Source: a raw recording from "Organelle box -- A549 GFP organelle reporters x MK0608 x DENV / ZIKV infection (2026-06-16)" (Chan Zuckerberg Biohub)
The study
Live A549 human lung adenocarcinoma cells carrying one GFP organelle marker and one mCherry virus reporter are imaged every 6 h on a spinning-disk confocal, with or without dengue or Zika virus, and with MK-0608 (an inhibitor of viral genome replication) or its solvent DMSO.

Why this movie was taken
It is one field of well D5 (Zika virus plus 30 µM MK-0608), one of 16 listed for this condition with this marker; fields may overlap and are not independent replicates. Comparison wells are uninfected with DMSO or drug, and Zika with DMSO. Top left: GFP-TOMM20, mitochondrial outer membrane (maximum projection, possibly not spanning the full cell depth). Top right: label-free phase, one plane. Bottom left: mCherry pAL17, a ZIKV translocation sensor; from general knowledge, such sensors sit at the endoplasmic reticulum and enter the nucleus when cut by viral protease. Bottom right: merge, GFP green, mCherry magenta. Four frames, 0, 6, 12 and 18 h after the first; filming began a few hours after virus addition, dose not given. 0.353 µm per pixel; gamma 0.7, bright parts may saturate; no bleaching, drift or focus correction. Cells may move, divide or detach unseen between frames.

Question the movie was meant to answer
With virus and drug both present, what do the sensor's distribution and the mitochondria look like over 18 h, and do they change?

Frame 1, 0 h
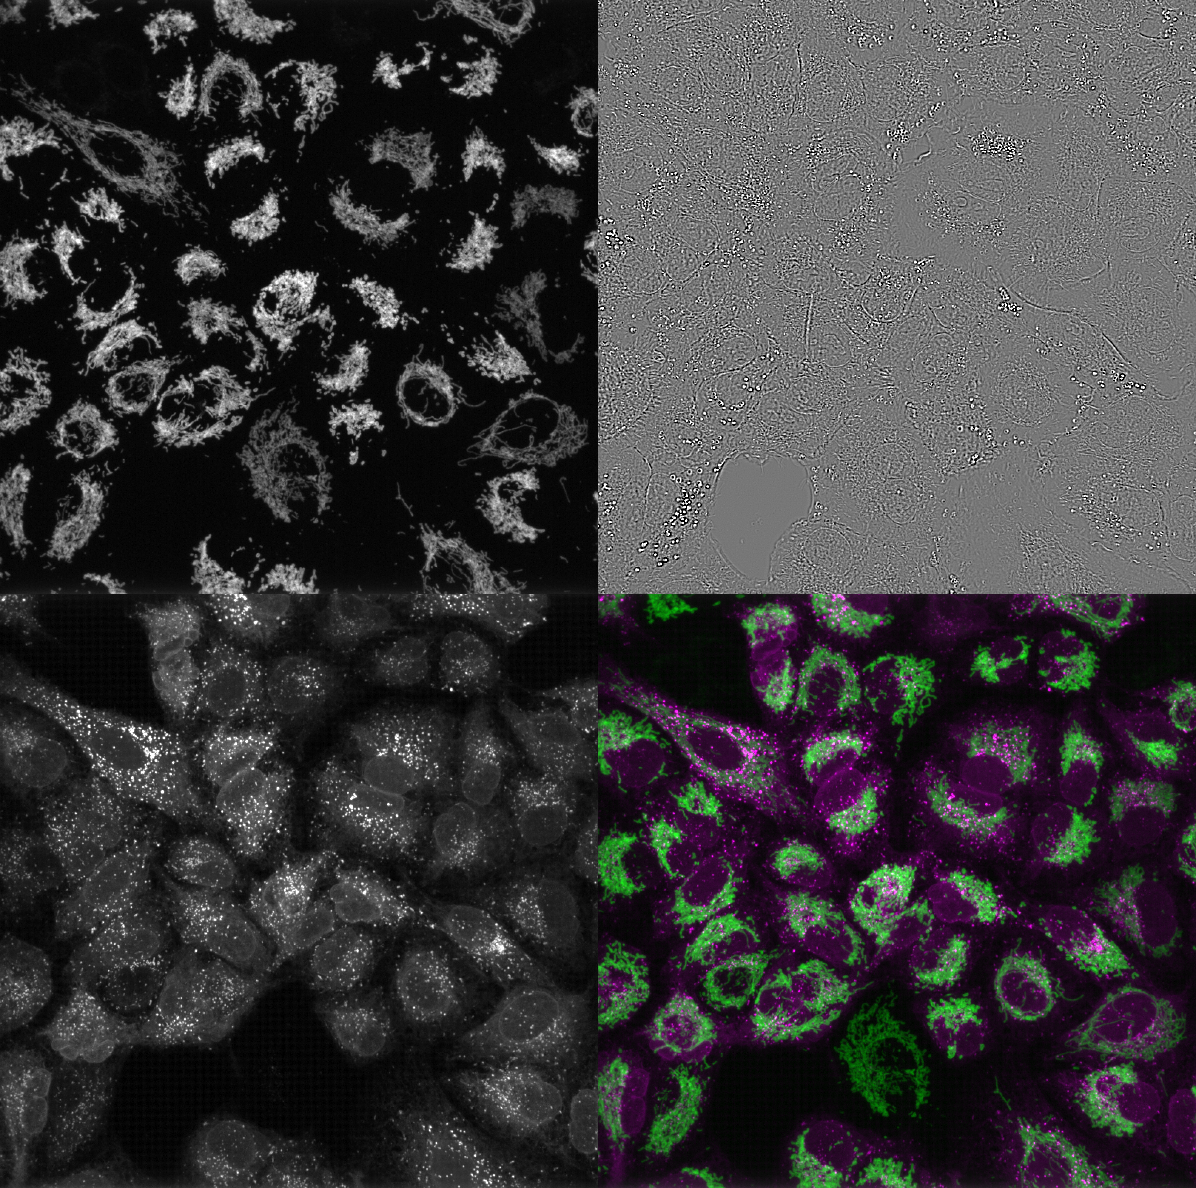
These A549 lung cells supply what Zika needs: an endoplasmic reticulum where its RNA is translated and copied, and mitochondria that provide energy and, through MAVS on their outer membrane, relay antiviral signals. In Zika infection generally, the ER-bound protease NS2B-NS3 cuts the viral polyprotein; here it should also cut pAL17, freeing mCherry to enter the nucleus. MK-0608 should block genome copying but not the protease itself, so the sensor tests indirectly whether enough protease accumulates despite the drug.

At this first time point, a few hours after virus addition, most cells hold the sensor in the cytoplasm, as a diffuse, probably ER, pool plus many bright puncta. Nuclei appear as smooth discs, often faintly rimmed and not clearly brighter than the cytoplasm, so widespread cleavage is not evident. A few nuclei are already lobed. The puncta may be lysosomal mCherry or sensor aggregates; uninfected cells carry them too. One cell beside the cell-free gap has TOMM20 but almost no sensor, and a nearby pair elsewhere has no visible sensor and very faint TOMM20, so these cells cannot report infection.

TOMM20 shows mitochondria gathered beside or around nuclei, many as dense one-sided caps of short tubules, while some cells keep long filaments. Uninfected fields show the same variety, and some lobed nuclei, at this time, so neither needs virus.

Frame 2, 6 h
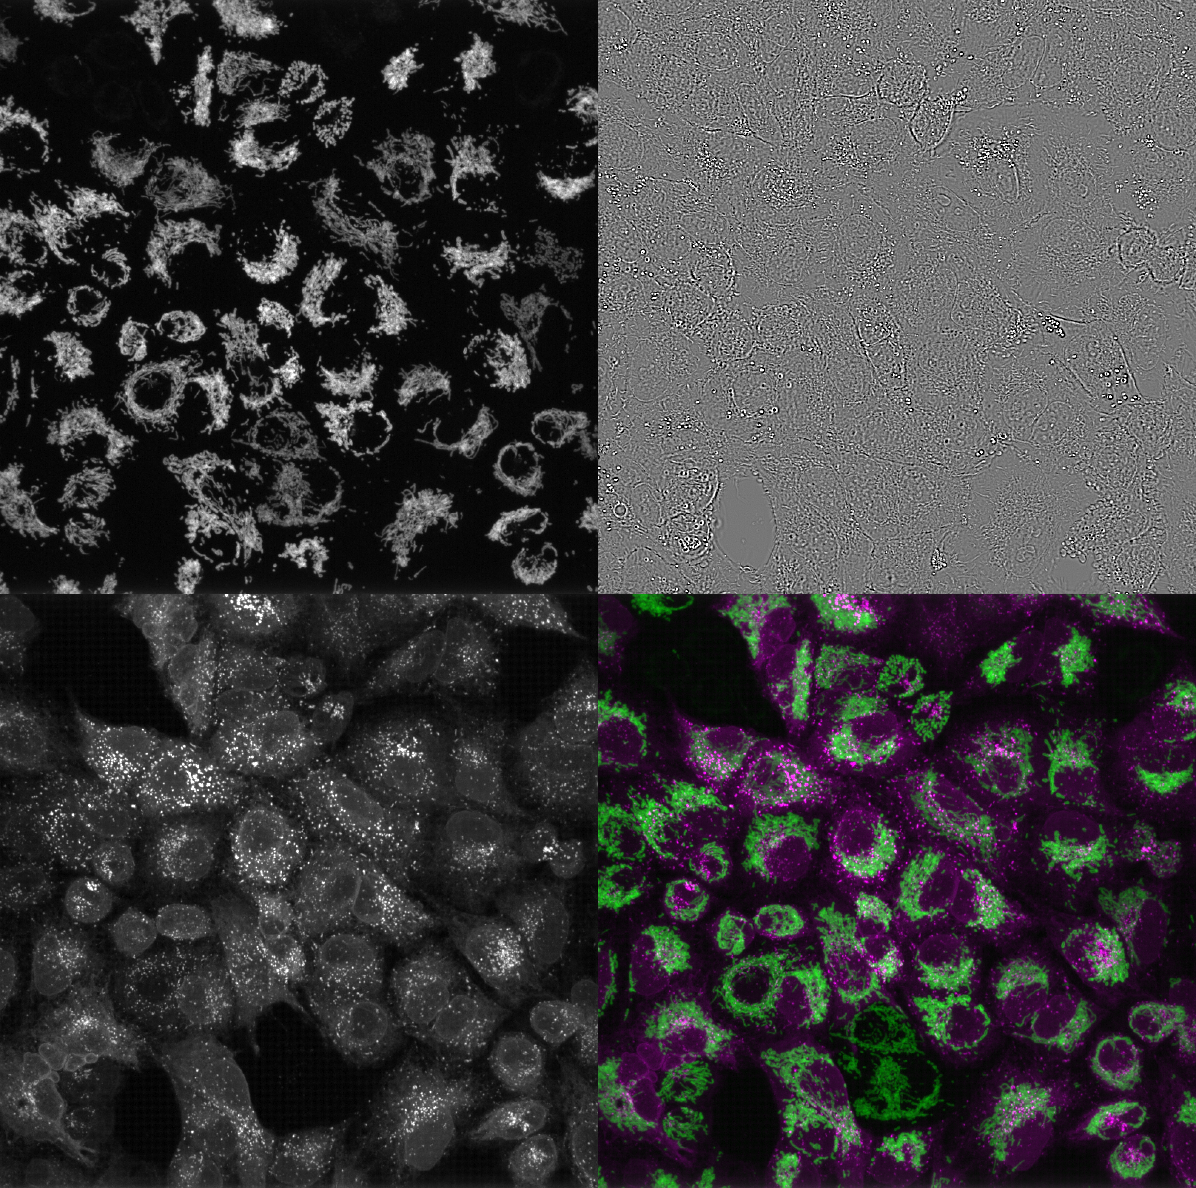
The cells probably kept dividing over these six hours. Several small, rounded neighbours of similar size have appeared, each with a compact nucleus and its own ring or cap of mitochondria, as expected of daughters respreading after mitosis; at least two such pairs are still rounded in phase. Cells lacking the sensor make natural lineage marks: the one next to the gap seems to have become two with matching dim TOMM20, and the faint pair elsewhere has become a group of four. The elongated, puncta-rich cell has likewise been replaced by two puncta-rich cells nearby, perhaps its daughters. No cell was caught in mitosis, so these lineages are inferred. Cells have also spread into the cell-free gap, shrinking its bare surface from roughly 580 to 160 square micrometres. The culture is therefore growing and moving, with no sign of widespread death.

pAL17 remains cytoplasmic and punctate, and most nuclei are no brighter than their surroundings. This alone does not show the drug working: in Zika-infected fields given only solvent, few nuclei stand out at this time either, so protease has probably had too little time to build up. Mitochondria still range from dense caps to long filaments, without general fragmentation. The new small rings probably reflect cell rounding and division rather than infection.

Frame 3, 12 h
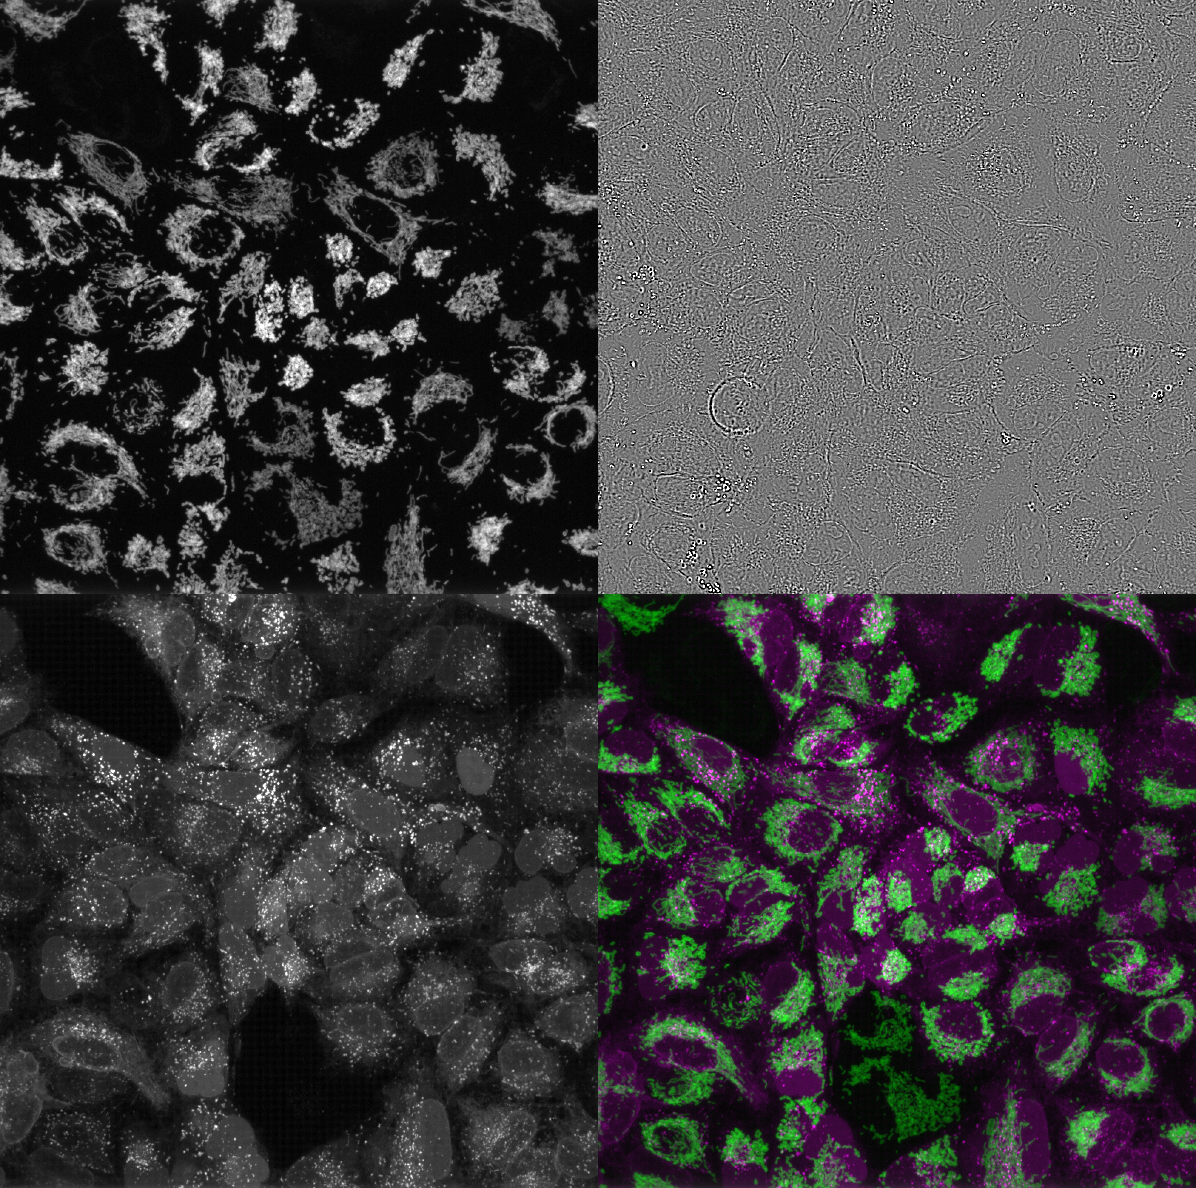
A minority of cells are probably now cleaving the sensor. Several nuclei, including one beside a dense mitochondrial cap and others in separate parts of the field, hold smooth mCherry roughly two to three times brighter than their diffuse cytoplasm, which was not evident in such cells earlier. Uninfected fields, with or without drug, show no such smooth, filled nuclei at this time, so viral NS2B-NS3 is likelier than leakage or a change in focus. Some protease has therefore accumulated despite MK-0608, through incomplete block or translation of incoming genomes. Yet the response is sparse: in Zika-infected fields given only solvent, about 25 nuclei already stand out against a handful here, as expected if the drug is slowing genome copying. Most cells here keep cytoplasmic, punctate pAL17.

Mitochondria form short, bead-like, compact clumps in a crowded central group, but across the whole field they are no less filamentous than before. The two sensor-poor cells also lost filaments, so this change cannot be tied to the sensor. Neighbours retain long, sharp filaments, so defocus is unlikely; stress, crowding, recent division, drug or infection could each contribute, and uninfected drug-treated cells can look similarly coarse.

The culture remains viable: cells have closed the cell-free gap, with the sensor-poor cells lying in the part that still looks empty of mCherry, and one rounded cell with scattered, short mitochondria is probably in mitosis.

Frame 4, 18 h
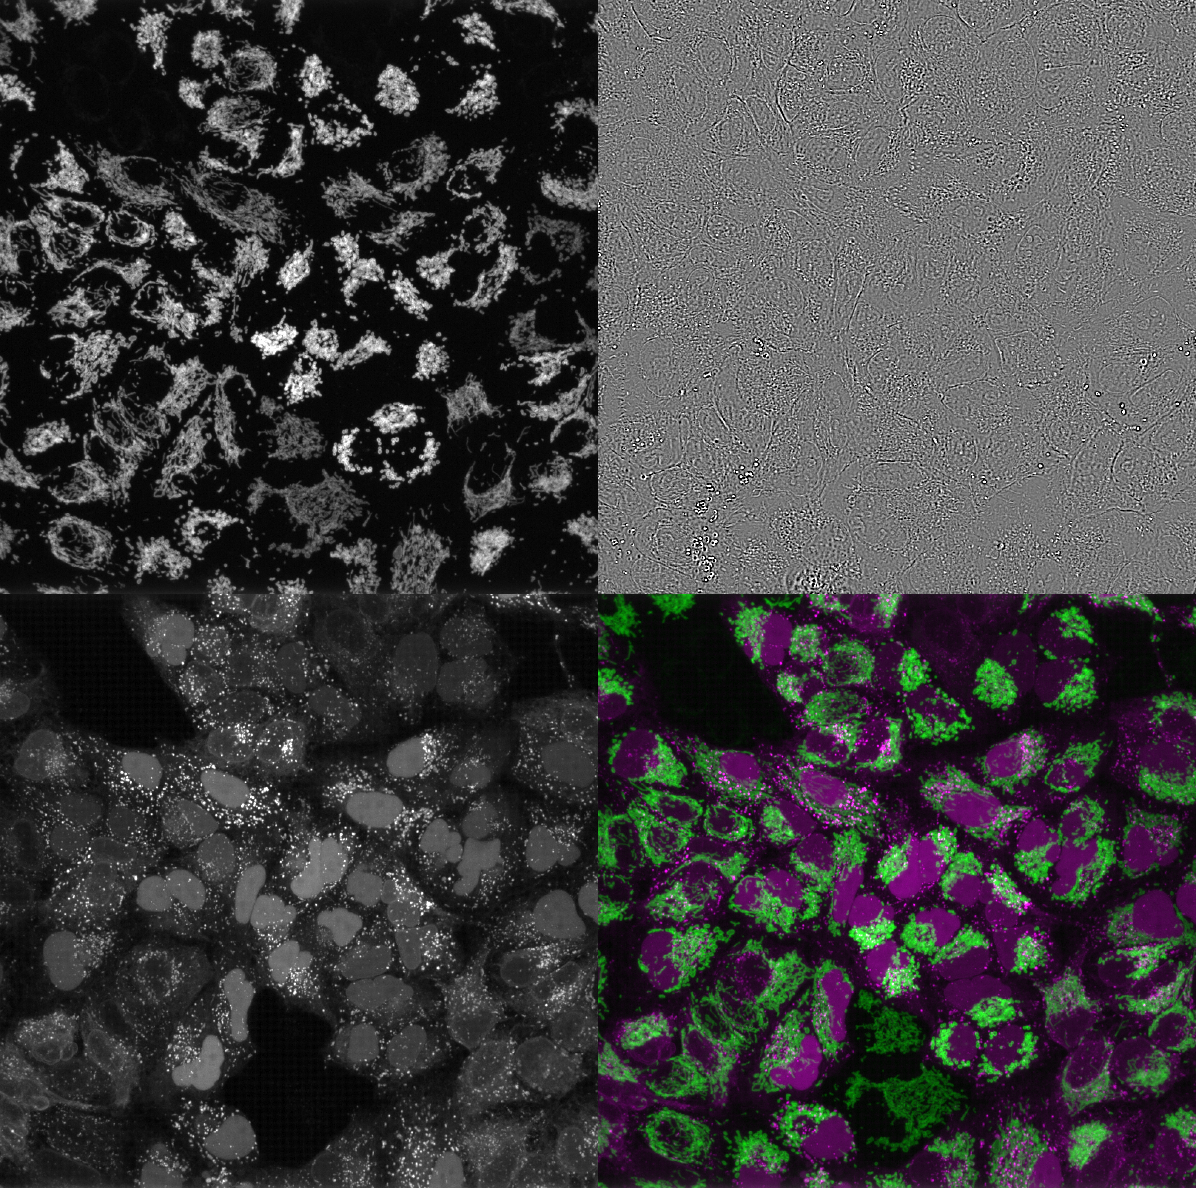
Sensor cleavage has spread: about two dozen cells, especially through the centre, now hold smooth mCherry in nuclei typically about four times brighter than the diffuse cytoplasm, which has darkened around them as expected when an ER-held pool is released. Uninfected fields, with drug or solvent, show no such nuclei even now, so NS2B-NS3 is the likeliest cause. Viral protease is therefore accumulating despite MK-0608, most simply through incomplete block of genome copying, although translation of incoming genomes and slow nuclear build-up could contribute. Zika-infected fields given solvent reached a similar number six hours earlier, so here the drug seems to delay the response more than prevent it. Some neighbouring cells keep dim nuclei, so the response is uneven, as staggered infection would produce.

Several bright nuclei are indented or lobed, with mitochondria and puncta packed against the concave side. In astrocytoma cells, Zika's mature perinuclear replication compartment bends the nucleus into a bean shape [PMC8699624], but no marker shows one here. Lobed nuclei were present at the first time point and occur in uninfected cells, and mCherry filling makes the outline easier to see, so shape alone does not mark infection.

The central cells' compact, beaded mitochondria now accompany bright nuclei, but the link is loose. Some bright-nucleus cells retain filaments, compact clumps also occur in uninfected drug-treated cells, and the field-wide loss of filament alignment is small, no larger than in uninfected fields. Where a single nucleus sat in a horseshoe of beaded mitochondria at 12 h, two moderately bright nuclei now share a ring of coarse mitochondria, probably a recent division. Most cells remain attached, so widespread death is not evident.

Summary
Zika RNA is translated at the endoplasmic reticulum, where NS2B-NS3 protease cuts the viral polyprotein and should also cut pAL17, freeing mCherry to enter the nucleus. MK-0608 should limit genome copying, and so protease supply, without blocking the protease itself. At 0 and 6 h most cells kept the sensor cytoplasmic, as a diffuse pool with puncta, and few nuclei stood out. The cells meanwhile closed the open space by 12 h and probably divided, since small, rounded, paired neighbours appeared by 6 h. At 12 h a few nuclei held smooth mCherry brighter than their cytoplasm. By 18 h about two dozen did, especially in the central cells, while others stayed dim. Such a delayed, uneven response fits protease building up at different rates between cells. Mitochondria varied from the start. Compact, beaded clumps formed in a central group from 12 h, yet filaments persisted elsewhere and the field as a whole changed little. Most cells remained attached, without evident widespread death.

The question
The sensor clearly changes: it is mainly cytoplasmic at 0 and 6 h, begins accumulating in a minority of nuclei at 12 h, and is strongly nuclear in many cells at 18 h. Uninfected fields with drug or solvent show no such filled nuclei, so viral cleavage despite the drug is the likeliest reading. Two Zika fields given solvent already had about 25 bright nuclei at 12 h, against 3 here and 8 in a second field of this well; at 18 h the drug-treated fields had 23 and 26, the solvent fields 36 and 29. MK-0608 therefore seems to delay cleavage rather than prevent it. In Vero cells the same compound nearly abolished Zika antigen at 11 µM and lost potency if added later than about 10 h [PMC4862633]; when it was added here is not stated. One well per condition and unmatched cell numbers keep this provisional. Mitochondria do not answer clearly: the loss of filament alignment here is small, no larger than in uninfected fields, although it was larger in the solvent-treated Zika fields and in the second drug-treated field, and some bright-nucleus cells keep filaments.

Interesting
1. Puncta persist beside bright nuclei at 18 h, so they may be a pool that protease cannot release, such as lysosomal mCherry. Uninfected cells have them too, so they are not made by infection. I am fairly confident they persist, but unsure of their identity. LysoTracker or LAMP1 co-imaging, and a cleavage-resistant sensor, would test this.

2. Mitochondria and puncta pack against the concave side of several bright, indented nuclei at 18 h. A Zika replication compartment bends the nucleus this way in astrocytoma cells [PMC8699624], but lobed nuclei were already present at 0 h and occur in uninfected cells, so the cause here is a guess. Staining for NS3 or double-stranded RNA, with a lamin marker, would show whether viral compartments fill the indentation.

3. A ring of coarse mitochondria surrounds two moderately bright nuclei at 18 h, where a single nucleus sat in a horseshoe of beaded mitochondria at 12 h. This is probably a recent or incomplete division. In an uninfected drug-treated field two adjacent rings of similarly coarse mitochondria appear at 18 h where there was one horseshoe at 12 h, so neither feature requires virus. Confidence is moderate for the two nuclei and low for the lineage. A membrane marker, full-depth stacks, a membrane-potential dye and shorter intervals would distinguish a binucleate cell from two daughters.

